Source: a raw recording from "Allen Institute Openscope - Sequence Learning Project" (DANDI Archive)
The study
Head-fixed mice on a running wheel passively watch three 2 s greyscale natural movie clips (A, B, C) while a multi-plane two-photon microscope images four visual cortical areas at two depths each. Random-order sessions come before and after training on the fixed sequence A-B-C. The study asks whether neurons come to predict a learned sequence, and whether this is common to several areas.

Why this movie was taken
It is one excerpt of many, not chosen for its content, from a random-order session with 2 earlier training sessions on record. Awake female mouse 677038, 106 days old, Cux2-CreERT2;Camk2a-tTA;Ai93(TITL-GCaMP6f); posteromedial visual cortex (PM), 267 µm deep, 26 min into the session. GCaMP6f in upper-layer excitatory neurons brightens when a cell fires. Left: fluorescence, fixed contrast. Right: same field as dF/F against each pixel's median in this clip, 0% black to +25% white; flickering speckle is noise. 142 frames over 59.26 s, about 0.42 s apart, each averaging 4 raw frames; smoothed; 1.21 µm pixels. Motion-corrected by the authors. Onsets (s): A 2.8, 4.8, 10.8, 28.8, 40.8, 54.8, 56.8, 58.8; B 6.8, 8.8, 18.8, 22.8, 24.8, 30.8, 34.8, 36.8, 46.8; C 0.8, 14.8, 16.8, 26.8, 42.8, 44.8, 50.8; grey -1.2, 12.8, 20.8, 32.8, 38.8, 48.8, 52.8. Recorded running speed is 0 throughout.

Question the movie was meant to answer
Which cells, if any, change brightness during the minute, when, and is there any consistent relation to the clips or grey screen?

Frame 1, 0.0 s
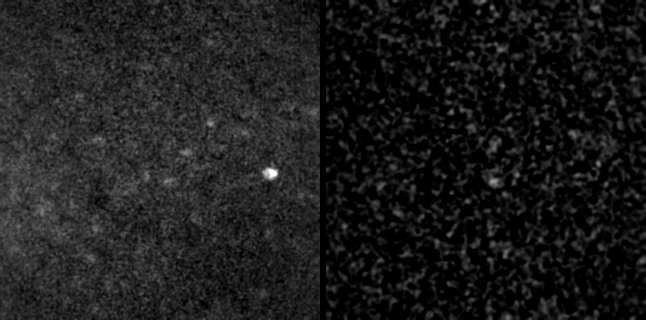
This plane lies about 267 µm down in PM, a higher visual area, probably near the layer 2/3 to layer 4 border. Its labelled cells are Cux2-lineage excitatory neurons, which receive input from V1, thalamus and other cortical areas and excite local and distant partners. When such a neuron spikes, calcium enters through voltage-gated channels, binds GCaMP6f and brightens the soma. The rise is fast and the decay takes a few hundred milliseconds, so brief events may fill only one or two of these averaged frames. In this mouse line many single spikes go undetected even in fast, close-up imaging [PMC8060029], so a dark soma is not necessarily silent. In other recordings upper-layer firing is sparse, so most cells should be quiet at any moment. Clips in random order, after two training sessions, allow a test of whether cells follow a particular clip, its absence, or neither.

The mouse is stationary and has viewed grey for 1.2 s, with clip C due at 0.8 s. The population is near its baseline: only a few somata stand out faintly from diffuse neuropil. One dim central cell sits modestly above its own median, possibly weak firing or the tail of an earlier event. The brightest soma, across the field from most of the others, shows no comparable rise, so its brightness probably reflects high indicator content or sustained calcium rather than a burst now.

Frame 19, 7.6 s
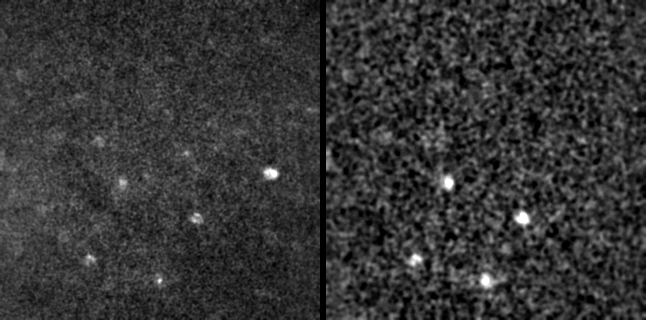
Small, changing groups of neurons fire over this interval, as expected for sparse coding. One central soma is already bright at C onset, so the clip did not start its burst; a close neighbour joins it 0.5 s in. By 1.7 s both are near baseline, while one strong cell at the opposite edge, another far from it and a weaker third are active. Late in the first A, a soma below the steady bright cell fires for about 0.8 s, and the central soma fires again, continuing into the second A. Different neurons may therefore follow successive parts of a clip, though one trial cannot show it.

The lowest soma bursts late in the second A, just before B is due, and a thin process about 80 µm long brightens with it, probably a dendrite in the plane carrying calcium from back-propagating spikes. About 0.8 s into B it is still bright and three other separate somata have joined it. B may have driven those three, but it cannot have started the fourth.

The surroundings also rise above their median, adding nearly the same absolute signal to dim and bright tissue. Stray screen light does this more readily than neuropil calcium. The brightest soma stays steady.

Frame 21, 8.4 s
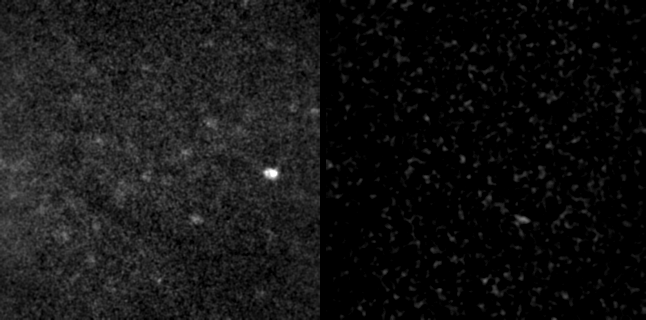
The four neurons active early in B stop firing, or nearly so, and their calcium is cleared within about 0.8 s, as expected for brief bursts reported by GCaMP6f. They do not fade together because they did not start together. The lowest soma, which began before the clip, has lost most of its signal by 1.2 s into B and its process is no longer visible. Of the three that joined later, the one nearest the steady bright cell stays strong at 1.2 s, and by 1.6 s it alone keeps a weak trace, so it probably fired longer or more strongly. A small spot beside the lowest soma appears only at 1.2 s, perhaps another cell or a process briefly active. No new group replaces them, so any drive shared by the three later cells was probably tied to one part of the clip.

The whole background also falls below its median within one frame, while the brightest soma barely changes. Such an even drop fits changing screen light better than summed neuropil calcium. The four somata also lose contrast against their surroundings, so their decay is real.

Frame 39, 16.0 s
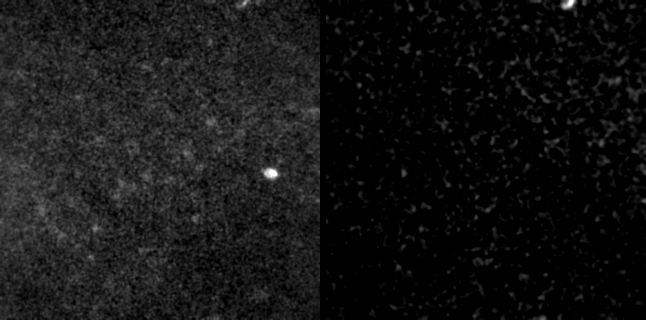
The neurons still fire in brief, scattered bursts, and the second B does not repeat the first. An edge soma is active around its onset, but about 0.9 s in, the four somata co-active at that phase of the earlier B show no clear rise, so their joint firing was either unreliable from trial to trial or partly spontaneous.

During A, the strongest event is a burst 1.0 s in by the central soma that also fired in both earlier A clips. It has nearly faded at 1.4 s, when a soma below the steady bright cell, the one active late in the first A, rises weakly; a different central cell bursts at 1.8 s. Three A clips in a row have therefore engaged the first cell, though at different phases, and it was also active at the first C onset.

Grey does not silence the population: a tiny spot, perhaps a process, brightens first, then one of the four early-B somata fires strongly, peaking 1.5 s into grey and fading by the time C is due. It is therefore not tied to B, and with random order spontaneous activity explains this better than anticipation. At 1.2 s into C these are quiet and one soma at the field's edge fires strongly.

The background again rises in B, falls through A and is steadier in grey, a clip-locked pattern that fits screen light.

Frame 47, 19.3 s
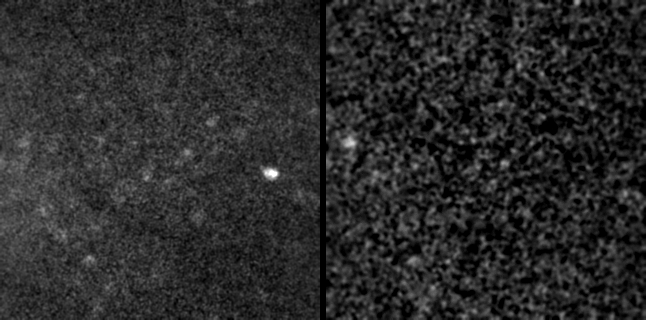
One central neuron departs from the usual brief bursts by staying active across a clip boundary. It brightens 1.6 s into the first C, peaks during the repeat and is only faintly raised 0.1 s into B. That 2.5 s span outlasts the GCaMP6f decay from a single burst, so the cell probably kept spiking. Its hollow profile fits cytosolic indicator excluded from the nucleus. Because it starts before the second C, the new clip's onset did not trigger it.

Other cells fire briefly around it. A soma at the field's edge is intense 0.4 s into the second C and mostly faded 0.4 s later; one below the steady bright cell follows, then one near the central neuron. The edge soma that was strong 1.2 s into the first C is not visible 1.3 s into the repeat, so its response was not reliable. At 0.5 s into B, a different soma, across the field, brightens.

The background is high early in C, falls as the clip proceeds and jumps again in B, still favouring screen light.

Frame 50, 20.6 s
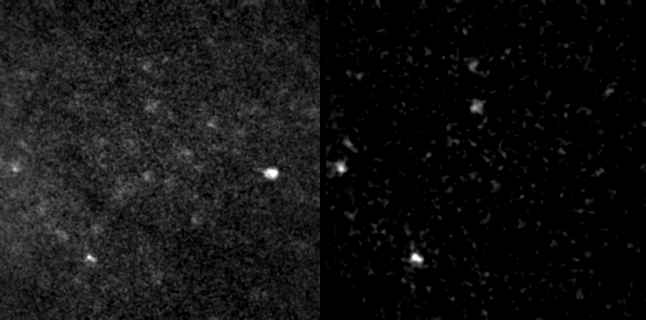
Neurons change over within this B clip, and a scattered group becomes active near its end. The soma across the field that was rising at 0.5 s stays bright at 1.0 s and largely fades by 1.4 s, so its spiking was probably confined to under a second. A low soma brightens at 1.0 s, weakens at 1.4 s, then becomes strongest at 1.8 s, suggesting two bursts rather than one decaying event. It is one of the four that fired together early in the first B, now active without its partners and mostly later in the clip. It was quiet in the second B, so any preference for B is loose in timing and unreliable. At 1.8 s a second edge soma and a weaker upper-central one join it, with a fainter spot above.

The strongest two brighten in raw fluorescence while their surroundings darken, so improved contrast alone cannot explain them. Grey is due at 20.8 s, so its onset probably did not trigger them; late clip content or spontaneous co-firing could have.

The background stays high until 1.4 s, then collapses, much as late in the first B. This repeated timing strengthens the clip-locked reading, most simply screen light.

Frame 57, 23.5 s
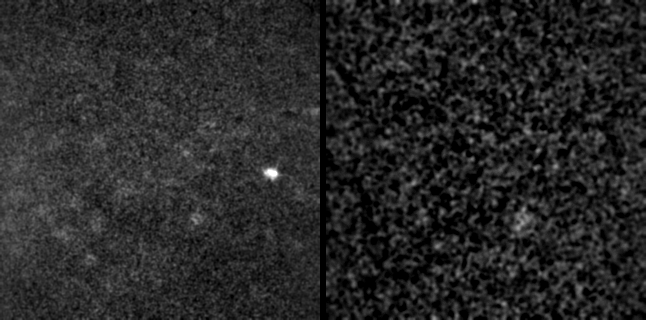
The late-B group falls silent as grey begins, and the network then goes quiet. At 0.2 s into grey the low soma keeps only a weak trace and its edge partner has nearly faded. Above that partner, the across-field soma from early in the clip is raised again, so it probably fired a second, later burst. By 0.6 s all are near baseline, and no soma stands out clearly in the rest of grey. Unlike the previous grey, this one shows no clear activity just before the clip.

B brings little at 0.3 s. By 0.7 s one soma below and across from the steady bright cell rises modestly, with a hollow profile. Its position matches the cell nearest the steady one among the four that fired at this phase of the first B, and not the cells active below it in A and C. This is a weak second response of one group member at the same clip phase, a first hint of locking to B. The other three do not join it, nor is the across-field soma of the last B clearly active.

The background rises in B as before. It dips just before onset, probably because that averaged frame includes the first, dark moments of the clip.

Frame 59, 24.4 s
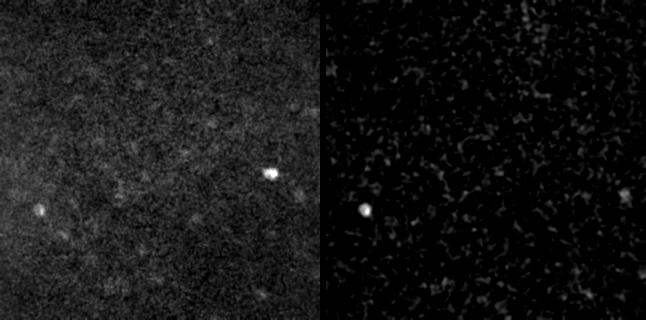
Activity passes from the hollow-profiled neuron to two others late in this B. That cell is barely raised at 1.2 s and indistinct from its surroundings by 1.6 s, so its firing was probably weak and brief. Beside the steady bright cell, a soma begins to rise at 1.2 s and is clearer at 1.6 s. Across the field, a soma that was quiet at 1.2 s becomes the strongest in the plane by 1.6 s, so it probably fired a burst within the last 0.4 s or so. Both brighten in raw fluorescence as their surroundings darken, so the rise belongs to the cells. A low soma is only faintly raised.

Late clip content or spontaneous firing could drive them. Neither belongs to the group that fired early in the first B, so this is a new pairing. B is due again at 24.8 s, a quick test of repeatability.

The background falls through late B for a third time, again favouring screen light.

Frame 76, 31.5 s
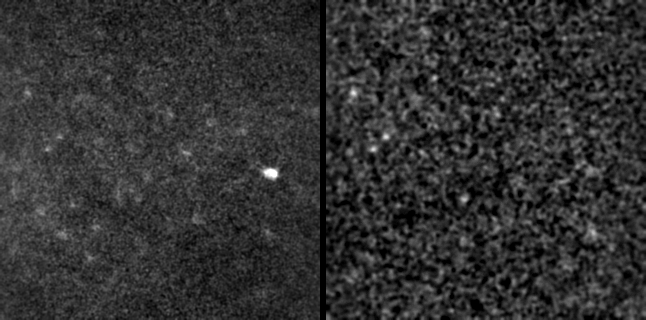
Several neurons fire much more strongly around the B-to-C change, and activity then passes to others. The across-field soma that burst late in the last B weakens early in the repeat, rises again by 1.3 s and is near its peak at 1.7 s, before C begins. This repeats its late-B timing, though it then stays active 0.9 s into C. An upper-central soma rises with it at 1.7 s and also outlasts a single burst, so both probably kept spiking. The earlier partner beside the steady cell does not return.

Late in C two other somata take over. A close neighbour of the across-field soma is intense from 1.4 s, and an edge soma, weak at 0.9 s, peaks at 1.8 s. The edge soma is the one that fired strongly late in the first C, a match in cell and phase, although the two C clips between did not engage it. Both are already declining at 0.2 s into A, so A did not start them; the neighbour's trace lasts to 1.5 s.

The hollow-profiled soma is again weakly raised 0.4 to 0.8 s into the repeated B. At 0.7 s into the next B only small spots appear, one on the edge soma.

The background is low late in A and high in B, fitting screen light.

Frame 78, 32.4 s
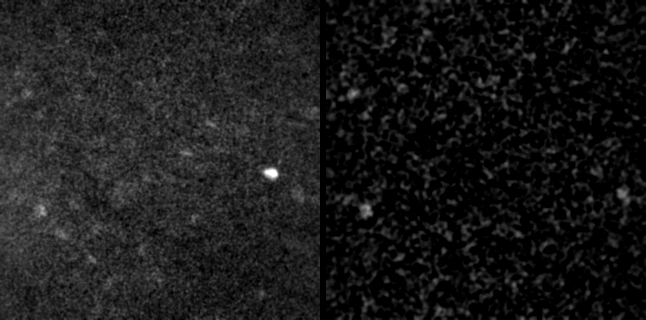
Two neurons become active late in B, in a pattern that may repeat an earlier presentation. At 1.6 s into the clip, a soma across the field and another beside the steady bright cell stand out, though neither was clear at 1.2 s. Both brighten in raw fluorescence while their surroundings darken, so probably each has just fired. Their positions and timing resemble the pair seen at 1.6 s into the B that began at 22.8 s, and the across-field cell may also be the one active late in the next B. This is the best hint so far of clip-locked firing, but the match is tentative and other B presentations lacked it. Grey is not due until 32.8 s, so it did not trigger them.

The small spots from 0.7 s mostly fade by 1.2 s, suggesting brief activity in processes or small parts of cells; one persists weakly, broader and more soma-like.

The background again collapses late in B, consistent with screen light.

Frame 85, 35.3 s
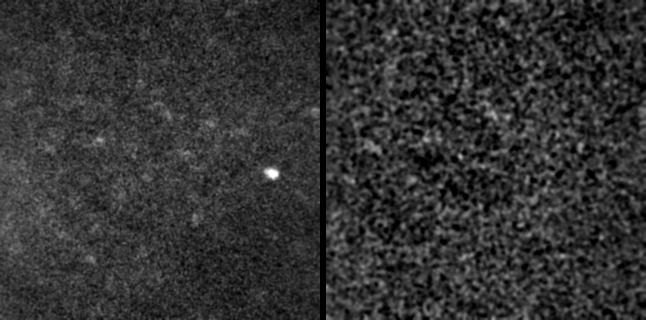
The late-B pair splits apart as grey begins, and activity passes briefly to another cell. At grey onset the soma beside the steady bright cell surges to about 27% above baseline, while its across-field partner stays at the weak 10% it had in late B, and an upper-central soma brightens. Because the pair was already rising in B and visual signals take tens of milliseconds to reach cortex, this surge probably reflects late-B firing. It is gone 0.4 s later, a fast drop even for GCaMP6f, so it was probably a very short burst; the partner lingers that long and then fades. An edge soma, faint at onset, now peaks and has nearly faded by 0.8 s. It could be answering the loss of the clip or firing spontaneously.

Grey then stays quiet apart from a small upper spot and a faint soma late on, with no clear anticipation of B. By 0.5 s into B only a few weak spots rise.

The background drops 0.1 s into B, then jumps. The dip recurs near this clip's onset, favouring screen light, though smaller changes within grey remain unexplained.

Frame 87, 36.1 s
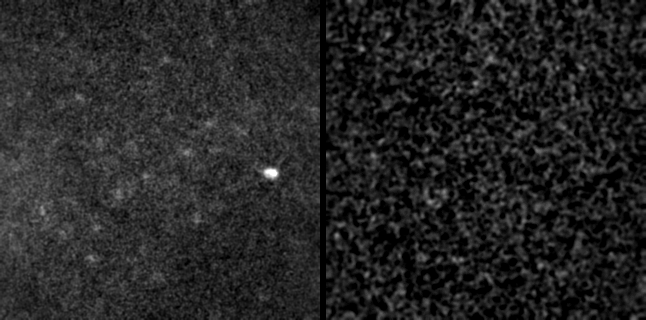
The population stays sparsely active midway through this B, with weak firing moving between single cells rather than a joint response. The spots that were faintly raised at 0.5 s are indistinct by 0.9 s, when a soma below and across from the steady bright cell rises modestly and a compact spot near the far upper edge peaks, perhaps a small cell or a process. The soma is the hollow-profiled one that also rose early to midway through three of the earlier B clips, strongly only in the first. The rise is close to the noise, but the phase is familiar. Both have largely faded 0.4 s later, as expected for a brief burst. By 1.3 s another hollow-profiled soma, across the field, is weakly raised while its surroundings darken, so it has probably begun to fire, though this too is barely above the noise.

The rest of the first B's four-cell group does not join in. The late-B pair is not yet clear, but its window, near 1.6 s, is still to come.

The background falls from 0.5 s to 1.3 s, reaching the same level it had at this phase of the B that began at 18.8 s. The clip-locked timing is therefore close, as expected for screen light.

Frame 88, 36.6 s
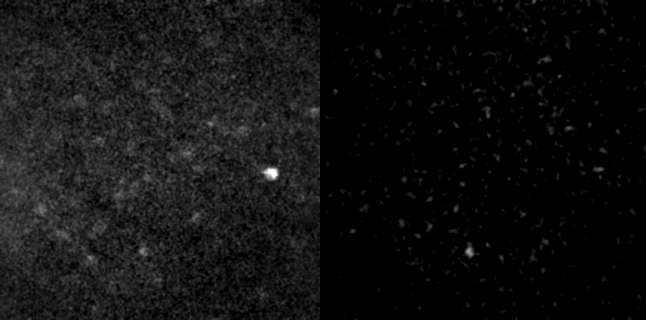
One neuron low in the field fires near the end of this B, while the late-B pair I was watching for fails to repeat. At 1.8 s into the clip a compact soma brightens that was not distinct at 1.3 s. It stands out in raw fluorescence although its surroundings darken, so it probably burst within the last few hundred milliseconds. The next B is due at 36.8 s, so its onset is not the trigger. A low soma was also strongest at 1.8 s into the B that began at 18.8 s, but that one lies about 60 µm away, so this is a different neuron and not a repeat.

Neither the soma beside the steady bright cell nor its across-field partner stands out, which weakens my hint of clip-locked firing in that pair. The hollow-profiled soma across the field has lost its weak rise, so it was a brief event or noise.

The background collapses again near clip end, as expected for screen light.

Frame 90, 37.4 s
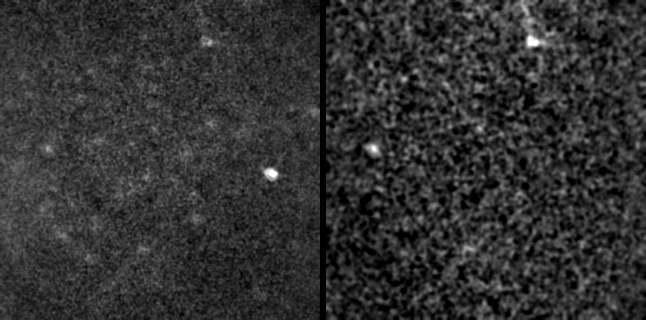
Two widely separated neurons fire together early in this repeated B. Neither is distinct 0.2 s after onset, yet by 0.6 s both are bright in raw fluorescence and far above the general rise in background, so each has probably just burst. In the upper cell, a thin process leading toward the field edge brightens with the soma. It is probably a dendrite lying in the plane, where back-propagating spikes can open calcium channels, although synaptic input could contribute.

The delay suits drive from the clip, but the same phase of the B just before brought only weak spots. Adaptation to a repeat would predict less firing, not more, so trial-to-trial variability or spontaneous firing remains likely.

The low soma that fired late in the last B stays raised across the boundary and is faint by 0.6 s, so its activity carried over rather than answering the new onset.

The background stays low at 0.2 s, then jumps, again as expected for screen light.

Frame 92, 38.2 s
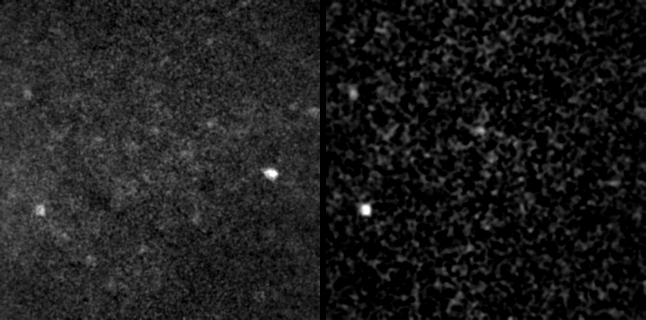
The early pair stops firing and activity passes to other neurons as this B proceeds. By 1.0 s into the clip the across-field cell of that pair is indistinct and the upper cell keeps only a weak trace, with its dendrite-like process barely above the noise. Both events were therefore probably brief bursts, with the upper cell's stronger or slightly later.

The hollow-profiled soma below and across from the steady bright cell is raised at 1.0 s and nearly gone at 1.4 s. It also rose weakly 0.9 s into the preceding B and strongly 0.8 s into the first, so it tends to fire early to midway through B, though faintly and not every time. At 1.4 s the soma that fired late in three earlier B clips becomes the strongest in the plane, brightening in raw fluorescence as its surroundings darken. Its return at almost the same phase, after missing the B just before, supports an unreliable late-B preference. A fainter cell above it is the edge soma that was strong late in two C clips, and a weak central spot is also raised. Grey is not due until 38.8 s, so it is not the trigger.

The background falls through mid-clip, again compatible with screen light.

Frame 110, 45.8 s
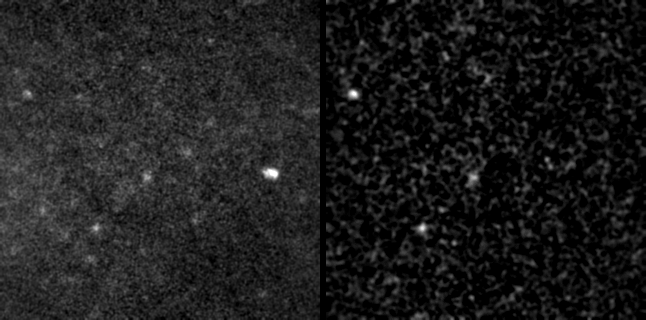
The neurons alternate between quiet and brief scattered activity, with the widest joint firing here in A. The late-B soma peaks 1.9 s into the clip with an upper-central cell, then fades steadily to a trace 0.7 s into grey. Two cells above the steady bright cell, near its edge, are then active, but all are quiet by A onset.

A soma below the steady cell fires strongly from 0.4 s into A, and at 1.2 s about six separated somata are raised, including another below it. That one lies about 35 µm from the cell that rose in two earlier A clips, so this is not a repeat. Shared drive from A or spontaneous co-firing could explain the group.

By 0.5 s into C the plane is quiet, so the pair active at that phase of the first C does not repeat. From 1.3 s the edge soma that was strong late in two earlier C clips fires again, peaking at 1.8 s. Three late-C bursts in the same cell, with only weak firing late in two B clips, make it a good candidate for clip-locked firing, although two C clips lacked it. It stays raised 1.0 s into the repeated C, when a low soma and the central neuron of the earlier C pair are also active.

Grey sits near the median level of the whole minute, so its dark background is unremarkable.

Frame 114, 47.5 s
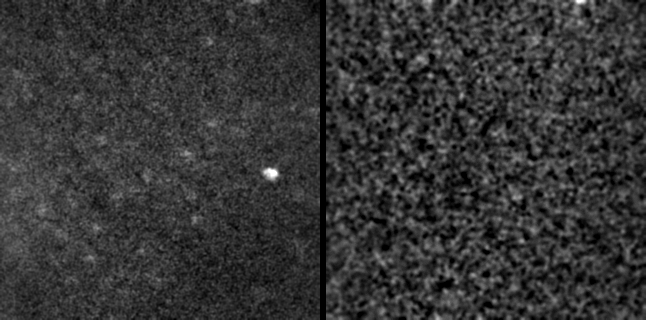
The neurons hand activity on late in C, then nearly all fall quiet as B begins. By 1.4 s into C, the upper and low somata are fading while the central one holds its signal above a darkening background, so it probably kept spiking. A soma at the side edge and a fainter neighbour of the central cell join it, and both are indistinct by 1.9 s. At that point a very compact spot with a dimmer, soma-sized surround flares between the central and steady bright cells. It is gone 0.4 s later, so this was probably a very short burst, perhaps in a soma with a process crossing it.

An upper-edge cell is raised late in C, absent 0.3 s into B and bright again at 0.7 s. Two bursts could explain this, but small shifts at the field's edge could too.

At 0.7 s into B, no four-cell group appears despite a strong background rise. That rise again follows B's onset without matching somatic firing, which favours screen light, though neuropil remains possible.

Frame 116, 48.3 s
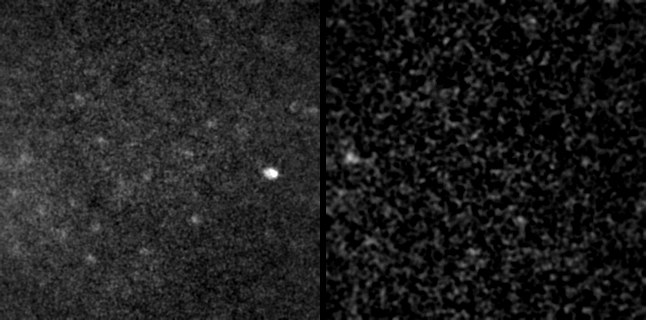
One neuron fires late in this B while the rest of the plane stays nearly silent. Far across the field from the steady bright cell, a soma that was indistinct at 1.1 s into the clip stands out at 1.5 s. It brightens slightly in raw fluorescence as its surroundings darken, so it has probably just burst. It is not the across-field neuron that fired late in four earlier B clips, which lies about 65 µm away and stays at baseline here. The phase is similar but the cell is not, so this event adds nothing to the case for that neuron, whose late-B firing fails this time. Grey is not due until 48.8 s, so its onset is not the trigger.

The hollow-profiled soma below and across from the steady cell keeps a weak signal at 1.1 and 1.5 s, at most faint firing, though again at its usual mid-B phase. The upper-edge cell is already quiet by 1.1 s, so its second rise was brief or an edge shift.

The background falls stepwise through late B again, still favouring screen light.

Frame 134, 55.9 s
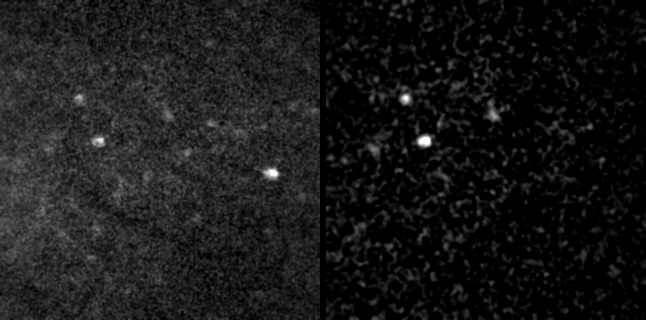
The neurons stay nearly silent through grey and into C, then a small group fires across the next grey and into A. Only faint or brief signals appear in the first grey and in C, where the edge soma active late in three earlier C clips does not fire. Within about 0.2 s of the second grey, an upper-central cell and a small upper spot are raised. At 0.6 s the central soma that fired in the first three A clips is strong, with the upper-central cell. It persists more weakly through grey while the upper-central one is lost by 1.8 s. By 0.7 s into A the central soma is strong again, and by 1.1 s a neighbour above it and, more weakly, the upper-central cell are raised. This recovery means renewed spiking, not slow calcium clearance.

Because the pair was active in grey, A alone cannot explain it. The central soma has now fired in four of six A clips, so A may raise its chance of firing on top of spontaneous activity. The cells below the steady one that rose mid-A earlier are not evident.

The background stays near mid level in both greys, varying far less than within clips, which again fits screen light.

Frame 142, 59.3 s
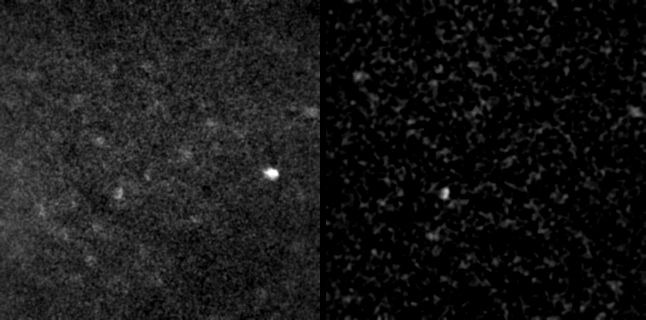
One neuron fires in repeated episodes across the run of A clips while others join briefly. The central soma fades to a trace by 1.5 s into the first A, then fires its largest burst of the minute around the second A onset, already near its peak as that clip begins, too early for the clip to have started it. It remains strong at 0.4 and 0.8 s and decays to a faint signal by the third onset. At 0.5 s into the third A it is not clearly raised. It has fired in most A clips but at no fixed phase, and also in grey, so A may make it more likely to fire without setting its timing.

An upper-central soma and one below the active cell accompany the burst at 0.4 s; the lower one fires again 0.5 s into the third A and is then the clearest in the plane. At 1.2 s two upper cells are raised, but the wider group of an earlier A does not return. An edge soma above the steady bright cell is strong from 1.6 s and around the third onset, too early for that clip to explain it, and soon fades.

Over the minute, cells fire sparsely in clips and grey alike. The late-C edge soma, the late-B soma and the weak mid-B soma are the best candidates for clip locking. Each missed several presentations, and no sequence prediction can be read from random order.

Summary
Upper-layer excitatory neurons in PM combine input from V1, thalamus and other cortical areas. When they spike, calcium entry brightens GCaMP6f. In this stationary mouse, firing was sparse: most somata stayed near baseline while none to about six fired clearly at a time, usually for under a second.

Four somata were co-active early in B (7.6 s), but the lowest, with a dendrite-like process, had begun before the clip; all were mostly silent by 8.4 s. One central neuron stayed active for about 2.5 s across two C clips (16–19 s). At 20.6 s a low soma, an edge soma and an upper-central soma were raised together. Two cells began strong firing late in B and carried it into C near 26.9 s, and about six were raised mid-A near 42 s. Grey contained both firing and quiet. A soma active in grey near 53 s fired again during A at 55.9 s and most strongly around 57 s. At 59.3 s a different soma was clearly raised. Surrounding fluorescence rose and fell with the clips.

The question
The movie answers this partly. It shows clearly that individual cells change brightness and when: at 20.6 s several somata are raised, at 35.3 s none stands out clearly despite a raised background, at 38.2 s one soma dominates, and at 59.3 s another does.

Some cells show a consistent but unreliable relation to a clip. An edge soma fired strongly 1.3–1.8 s into three of seven C clips (2.1, 28.6 and 44.6 s), and only weakly late in two B clips. An across-field soma fired from about 1.3–1.6 s into four of nine B clips (24.4, 26.5, 32.4 and 38.2 s), sometimes lasting into the next stimulus; the event at 48.3 s was another cell. A soma below the steady bright cell rose early to midway through B, strongly at 7.6 s and weakly in four or five others. A central soma fired in five of seven complete A clips at varying phases, but also in grey and at a C onset. When clip labels were shuffled among presentations, five of 53 cells were this consistent where about 0.5 would be expected, so some clip-related firing is likely; no single cell is secure, because activity also persisted between neighbouring presentations. No cell followed grey consistently. The four-cell B group never recurred as a group. One minute of random-order clips cannot test learned prediction.

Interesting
1. The background follows each clip: in B it rises soon after onset and falls near the end (low at 20.6 s, high at 35.3 s). It adds nearly the same absolute signal to dim and bright tissue. The same courses, at similar absolute size, recur in two other sessions of this mouse, three days earlier and ten days later, despite dimmer baselines, while grey is much steadier. Stray screen light is therefore the likely main cause; a smaller neuropil part is not excluded. Playing the clips with the laser off, then with the eye covered, would settle it.

2. One soma stays very bright with little visible change. It may have high indicator content, persistently high calcium or poor health. Constancy is clear, though its centre saturates the display; cause is unknown. Imaging at a calcium-insensitive wavelength, electrical recording and later histology could distinguish them.

3. Thin processes brightened with their somata twice: at 6.7 s, about 80 µm long, and at 37.4 s. These may be dendrites reporting back-propagating spikes. I am moderately sure each belongs to its cell. Faster imaging with a structural label, combined with somatic recording, could test whether their calcium follows spikes or also arises from local input.

